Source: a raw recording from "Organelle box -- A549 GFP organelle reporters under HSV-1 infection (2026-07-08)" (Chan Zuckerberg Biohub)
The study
Live A549 human lung adenocarcinoma cells, each well carrying one GFP-tagged organelle marker, are left uninfected or infected with mCherry-tagged herpes simplex virus 1 (HSV-1) at MOI 3 and imaged every 3 h on a spinning-disk confocal.

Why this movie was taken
It is one field of many (with this marker, 32 infected and 18 uninfected), not chosen for what it shows. This is infected well B3. Top left: GFP-tagged TOMM70, mitochondrial outer membrane, the archive's maximum projection, which may not span the cells' whole depth. Top right: label-free phase, one plane. Bottom left: the virus's mCherry, which fills infected cells, one plane. Bottom right: Hoechst (DNA), one plane. Seven frames, at 0, 3, 6, 9, 12, 15 and 18 h after virus was added; 0.351 µm per pixel. Fluorescence is reduced in size and shown at fixed contrast with gamma 0.7; the brightest parts can saturate. Bleaching, drift and focus are uncorrected. Cells can move, divide or detach unseen between frames. Fields of one well may overlap and are not independent replicates.

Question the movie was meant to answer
What, if anything, changes in the mitochondrial marker, cell shape, nuclei and viral signal over 18 h after virus is added, and when?

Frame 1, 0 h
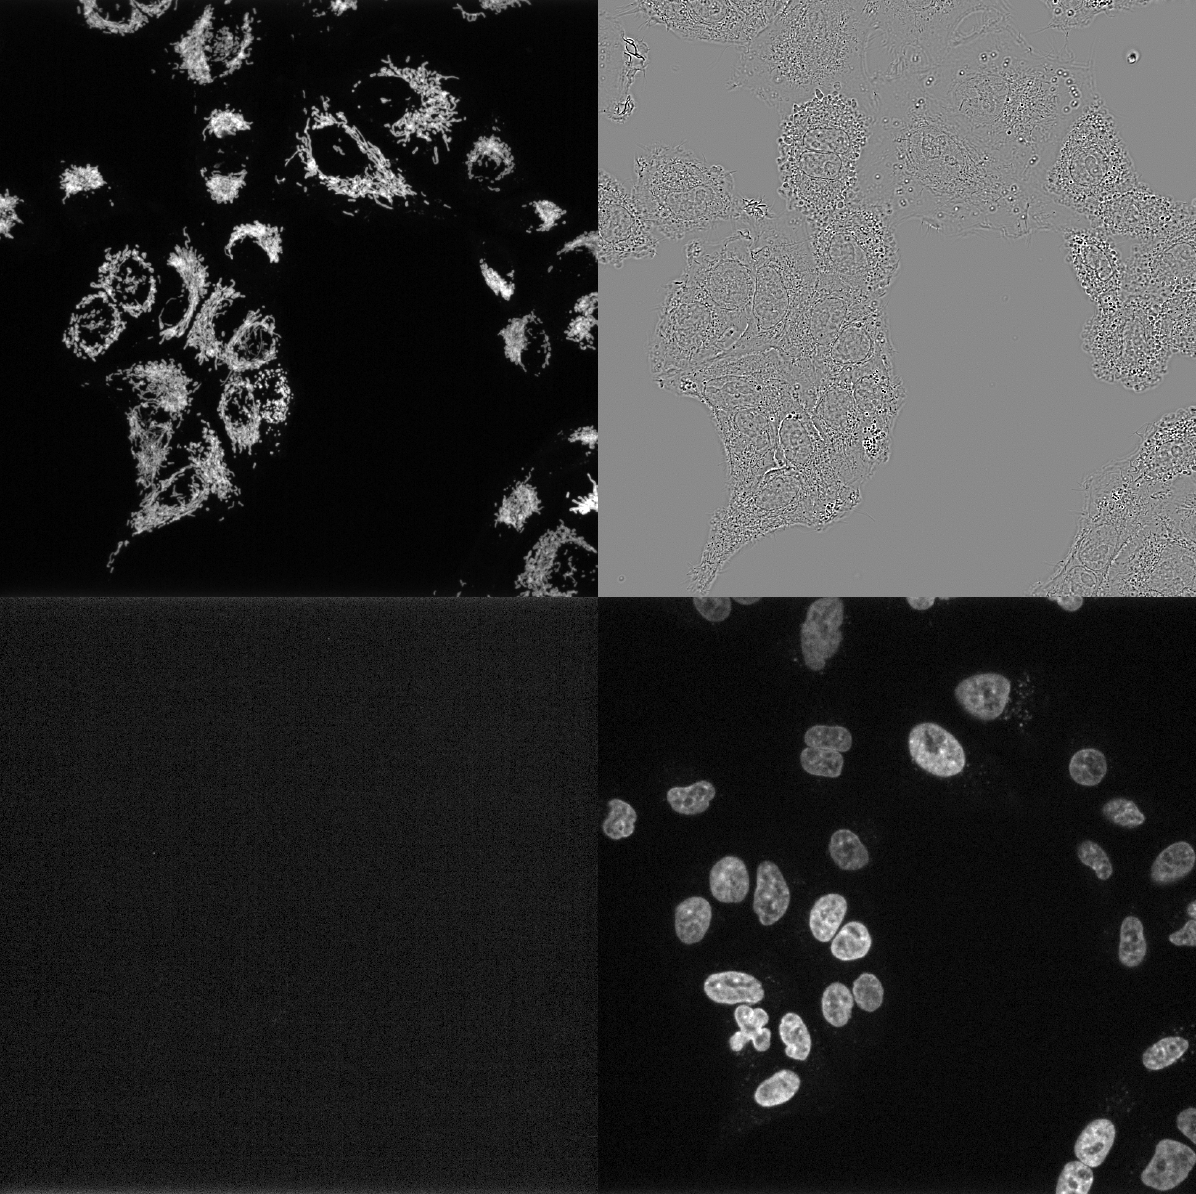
These A549 lung epithelial cells grow as flat, adherent islands, and TOMM70 marks the outer membrane of their mitochondria, where it is a receptor for proteins imported from the cytosol. Fusion, fission and transport along microtubules normally keep this network in flux. HSV-1 is known to send its genome into the nucleus, where viral replication compartments displace host chromatin, while viral proteins take over expression and eventually loosen adhesion. The experiment asks whether mitochondria, nuclei and cell shape change before, with or after viral expression.

At virus addition the cells look uninfected: mCherry is at background throughout, as expected, since virus-driven mCherry must first be transcribed and translated. That does not show whether particles have already bound. Mitochondria surround or cap the nuclei, forming long separate tubules in the large, spread cells but dense clumps in the more compact ones, probably because thicker cells stack them in projection. One cell at the edge of the central island already has punctate mitochondria, so fragmentation there cannot be credited to viral expression. Most nuclei are smooth ovals with textured chromatin and dark areas that are probably nucleoli; one is strongly lobed, a pre-existing abnormality. Phase shows spread cells with thin margins and many granules or vesicles.

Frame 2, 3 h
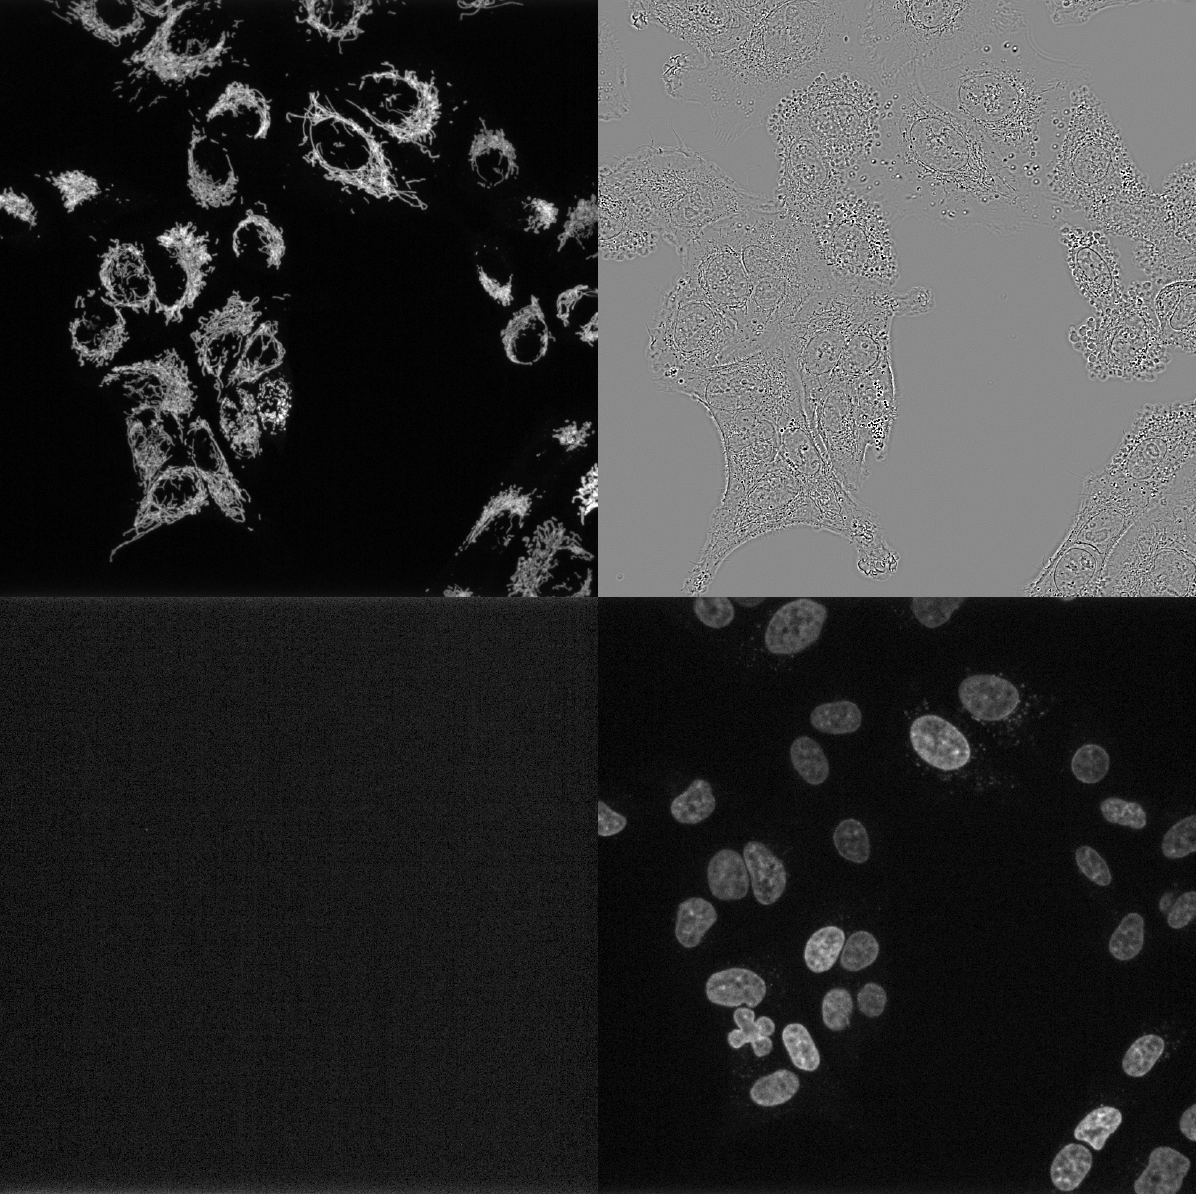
The mitochondrial networks have lengthened before any viral expression is detectable. In several central-island cells, especially the pair at its outer edge that held short rods and dots at 0 h, TOMM70 now outlines longer, looping tubules, and the large spread cells keep theirs; across the field the connected pieces are roughly 15% longer. Fusion has probably outpaced fission. Two other infected fields also lengthened over these 3 h, one of them only slightly, whereas three uninfected fields did not, so a response to the inoculum or to early infection is more likely than recovery from handling alone, although differences between wells remain possible. Elongation by 4 h of HSV-1 infection is reported in other cells (PMC11045090). The already punctate cell stays punctate, so the shift is not universal.

mCherry remains at background, so virus may have entered without yet producing detectable reporter. Nuclei stay mostly smooth and textured, with no clear chromatin displacement. Two nuclei that were pressed together have separated, each with its own mitochondria, as expected of recently divided daughters, though a binucleate cell is possible. The cells remain attached and motile: the island's edge has reshaped and extended new protrusions.

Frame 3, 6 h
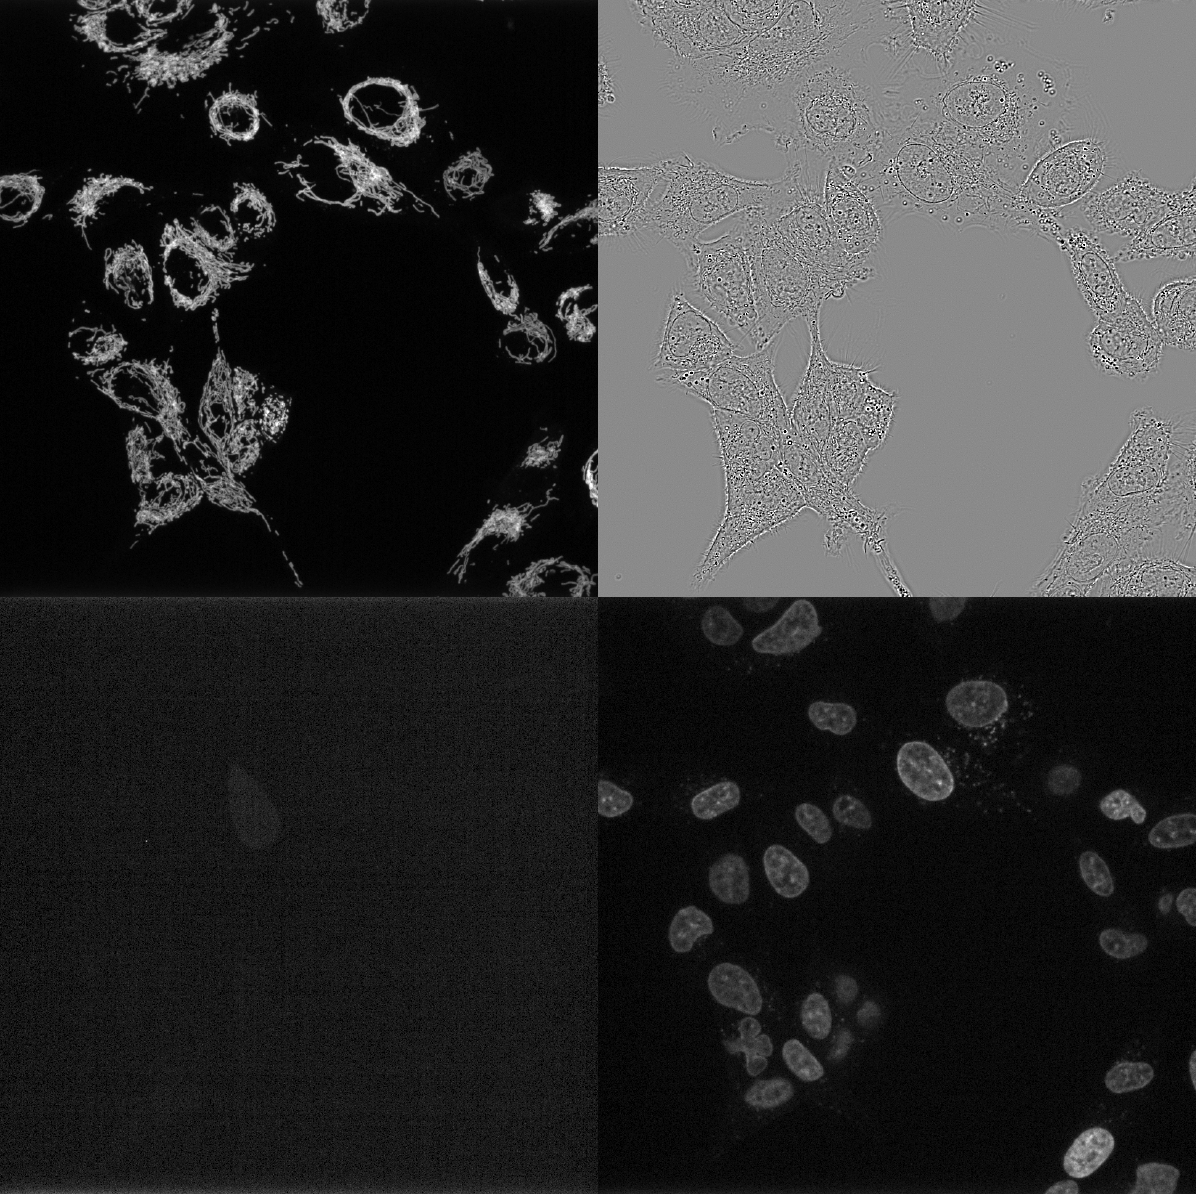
Viral gene expression has become detectable between 3 and 6 h, in just one cell: a tapered cell at the top of the central island is faintly and evenly filled with mCherry. Others may be infected but still below detection, since onset can differ by more than 3 h between cells even at similar viral dose (PMC5671993). The positive cell's mitochondria still curve around its nucleus as short tubules and rods, and its nucleus remains oval, so viral expression begins here without obvious mitochondrial collapse or chromatin displacement.

The mCherry-negative cells are already retracting. Part of the island has pulled apart, leaving a gap bridged by a thin process, and another process extends outward; mitochondria line up along both, probably on microtubules. Cell margins have lost their granular fringe and drawn into smoother, taut edges, and the area covered by cells falls from about 62% to 56%. Two other infected fields also shrink in this interval while three uninfected fields keep spreading, so this is probably an early effect of infection on adhesion or contractility in cells still below reporter detection, rather than recovery. Beside the persistently punctate cell, neighbours' mitochondria look shorter than at 3 h, while their nuclei have dimmed and blurred, probably because these cells have lifted out of the Hoechst plane.

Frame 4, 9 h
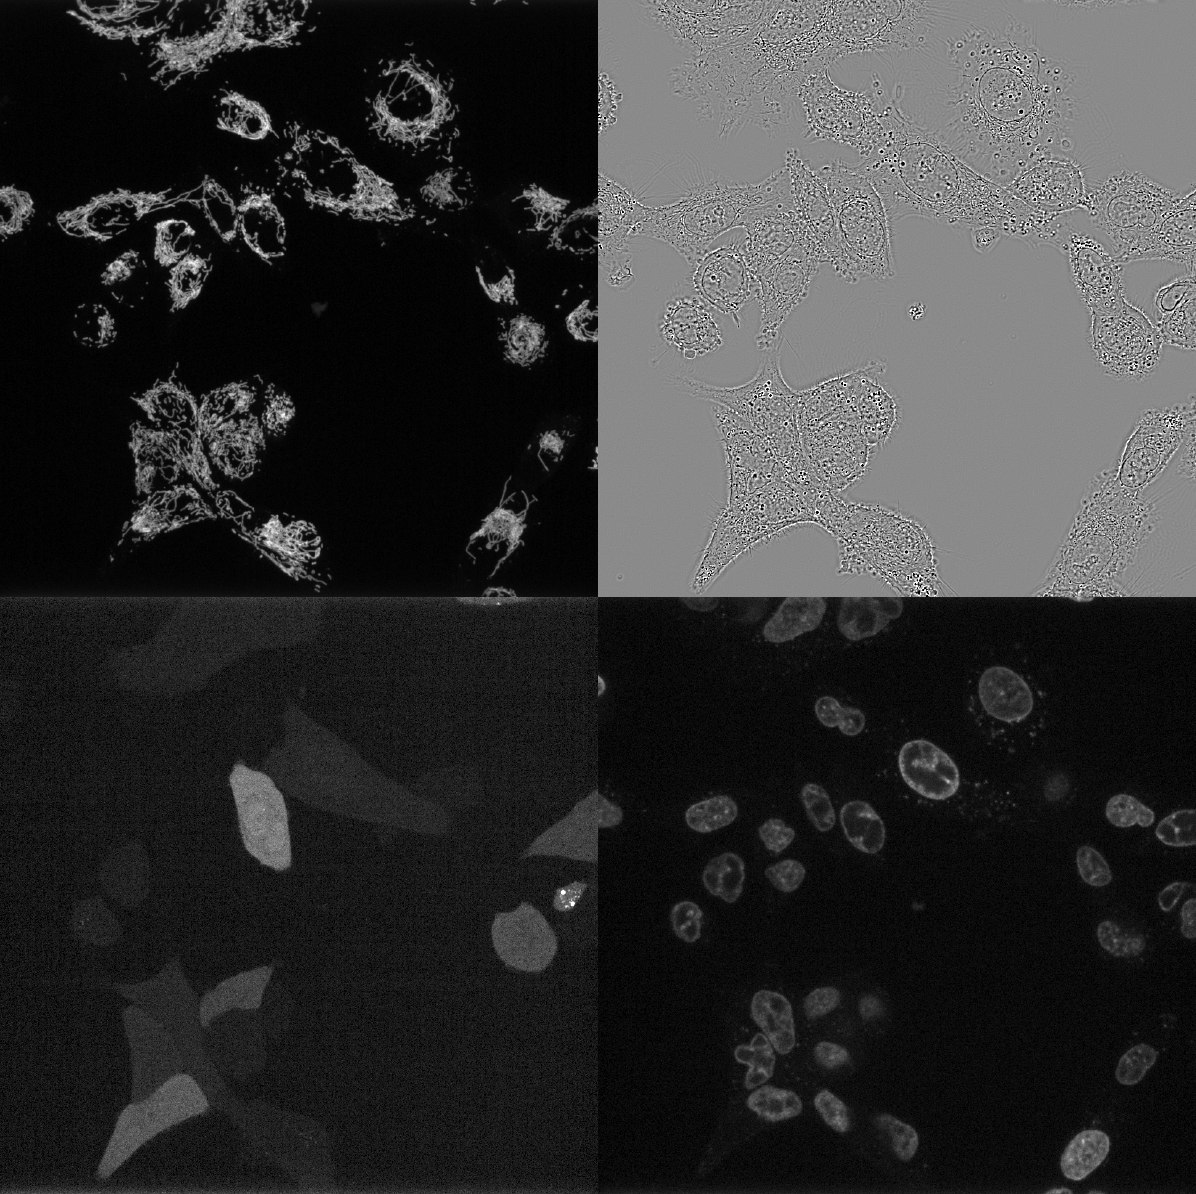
Viral expression has spread through much of the field, and infection is now reaching the nuclei. About 20 of some 32 nuclei in view lie in cells containing mCherry, including every cell of the lower island, at very different levels that probably reflect differences in viral dose and timing; the first positive cell is among the brightest. Its chromatin, and that of the large neighbour with much weaker mCherry, is pushed into a rim and internal strands around dark zones, as expected of expanding viral replication compartments. Two dimly positive cells that have rounded at the island's side already show the same pattern, so it does not require bright reporter.

Mitochondria respond unevenly. The large neighbour's long tubules have become shorter rods and scattered pieces, whereas the first positive cell keeps tubules around its nucleus. The two rounded cells show sparse, short mitochondria, though rounding may have carried some out of the projection. Reporter brightness therefore does not predict damage.

The island has split further. Two small nuclei now occupy the area where one larger nucleus lay; these cells lack clear mCherry, so division probably occurred unseen.

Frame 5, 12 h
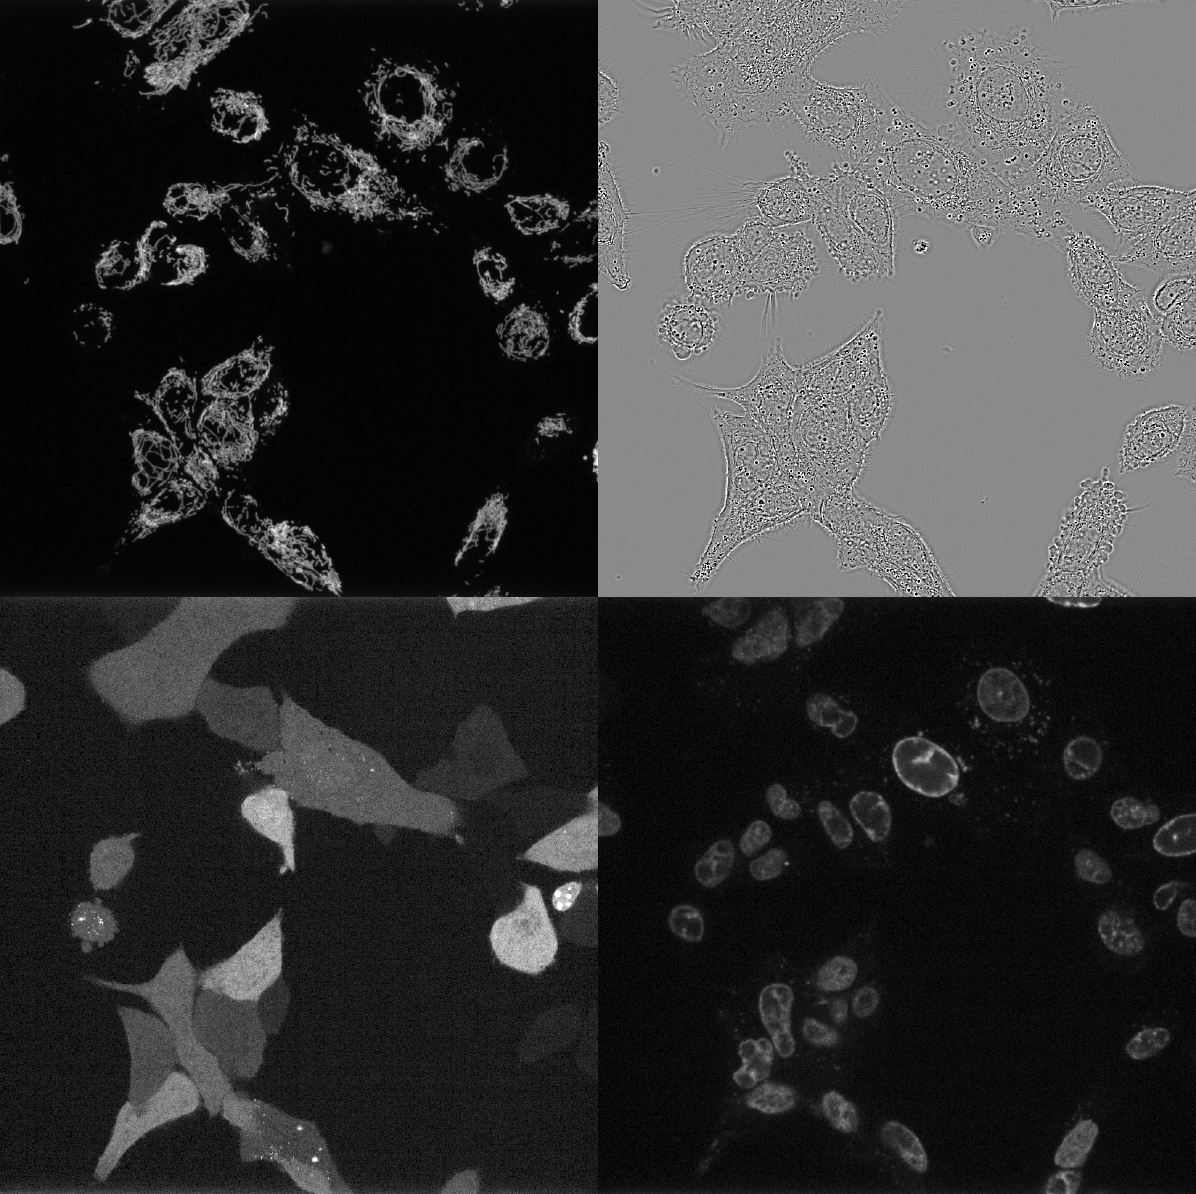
Viral expression has both intensified and spread to most cells, and nuclear replication is advancing in some of them. mCherry has brightened most obviously in the large central neighbour, and the lower island, already positive at 9 h, is several-fold brighter. The neighbour's nucleus has cleared further, leaving chromatin as a bright rim and one internal strand, which fits growing replication compartments. The large spread cell above it remains without clear mCherry and keeps fairly evenly distributed chromatin.

Mitochondrial responses still diverge. The first positive cell has retracted into a teardrop and lost its clear TOMM70 ring although its rimmed nucleus is still in view; its network may have dispersed, lost marker or left the projection. The large neighbour keeps rods and fragments, while brightening lower-island cells retain curved tubules. Of the two rounded cells, one now shows more mitochondria around its nucleus, so its sparseness at 9 h was probably partly positional; the other is still blebbing, with scant mitochondria and mCherry puncta that lie over its nucleus.

Another cell, near the edge of the field, has retracted and blebbed without detectable mCherry, so shape change can occur before any reporter shows.

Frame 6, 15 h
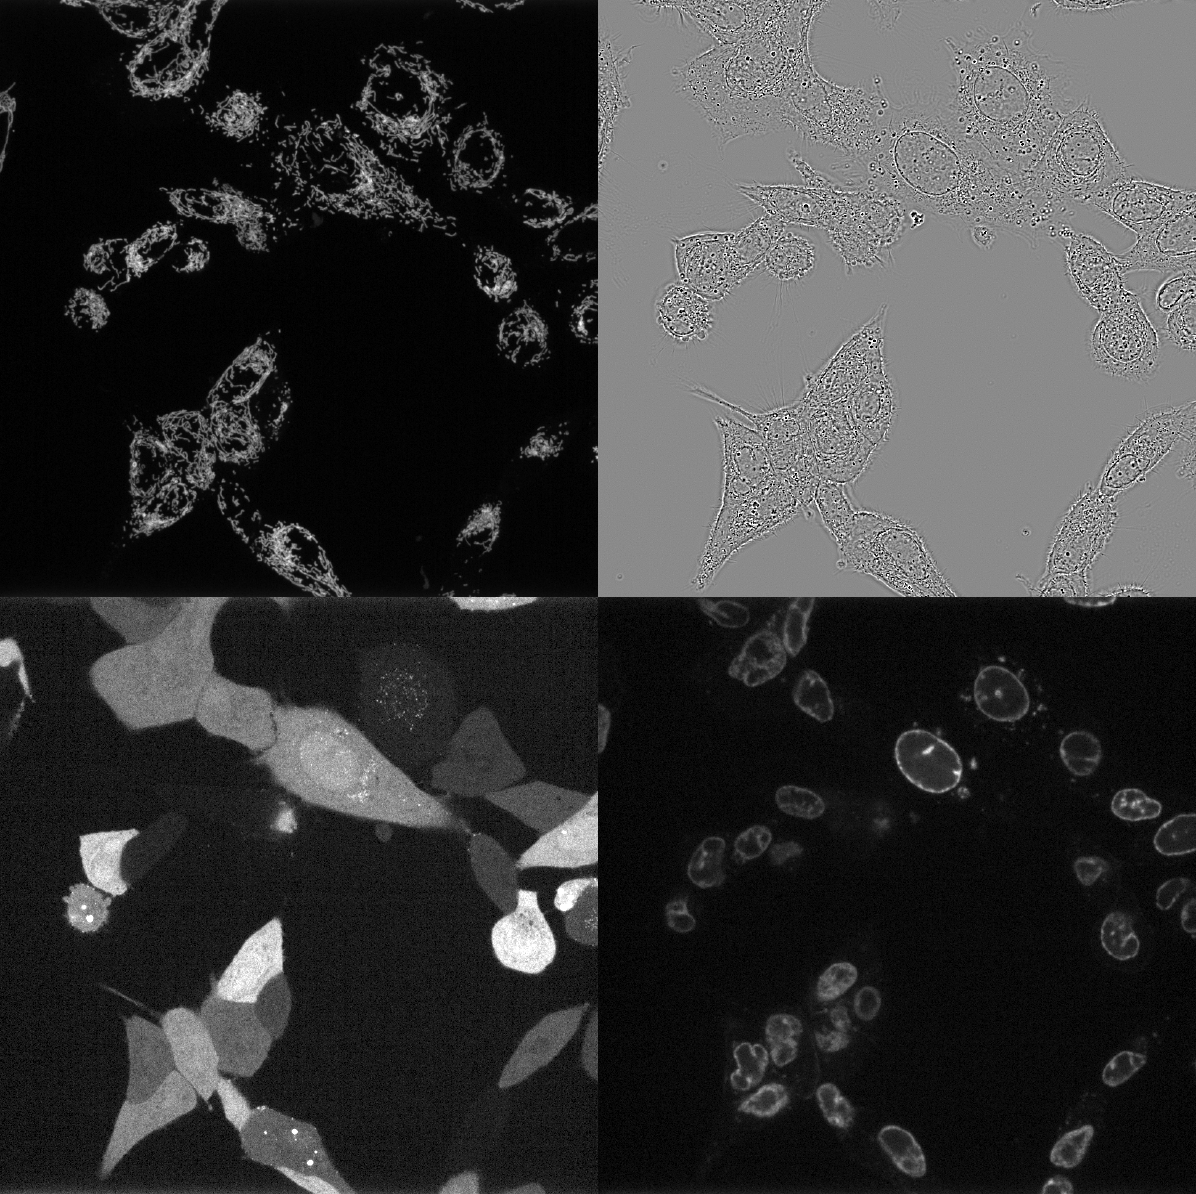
Nearly every cell in view now shows at least weak mCherry, and chromatin margination has become general: 17 of 18 well-resolved nuclei carry a bright rim around a cleared interior, against only occasional nuclei in three uninfected fields. One of the last holdouts, the large spread cell above the central neighbour, gains weak mCherry while its chromatin shifts from an even distribution to a rim and a central spot, consistent with viral replication compartments. Its mCherry puncta lie almost entirely over the nucleus, so they may be viral protein gathering inside it or on its surface. Its mitochondria form a looser ring with many short pieces. The neighbour's mCherry also strengthens, especially in its nucleus and in puncta beside it, possibly viral assemblies or degradative vesicles. Its short mitochondria persist, spreading into the tapered end.

The first positive cell is reduced to a small bright mCherry core over blurred DNA, but phase still shows a curved cell edge there and short mitochondria surround the core, so it has probably rounded up out of the plane; early death is possible. In the lower island, one positive cell has withdrawn its arm into a compact body, leaving a thin fibre.

The blebbing round cell shows denser TOMM70, so its earlier sparseness was probably partly positional, and its once-rounded companion is now angular again. The retracted, blebbed cell has smoothed and elongated and is now faintly positive with rimmed chromatin, so its blebbing was reversible and probably came early in its infection.

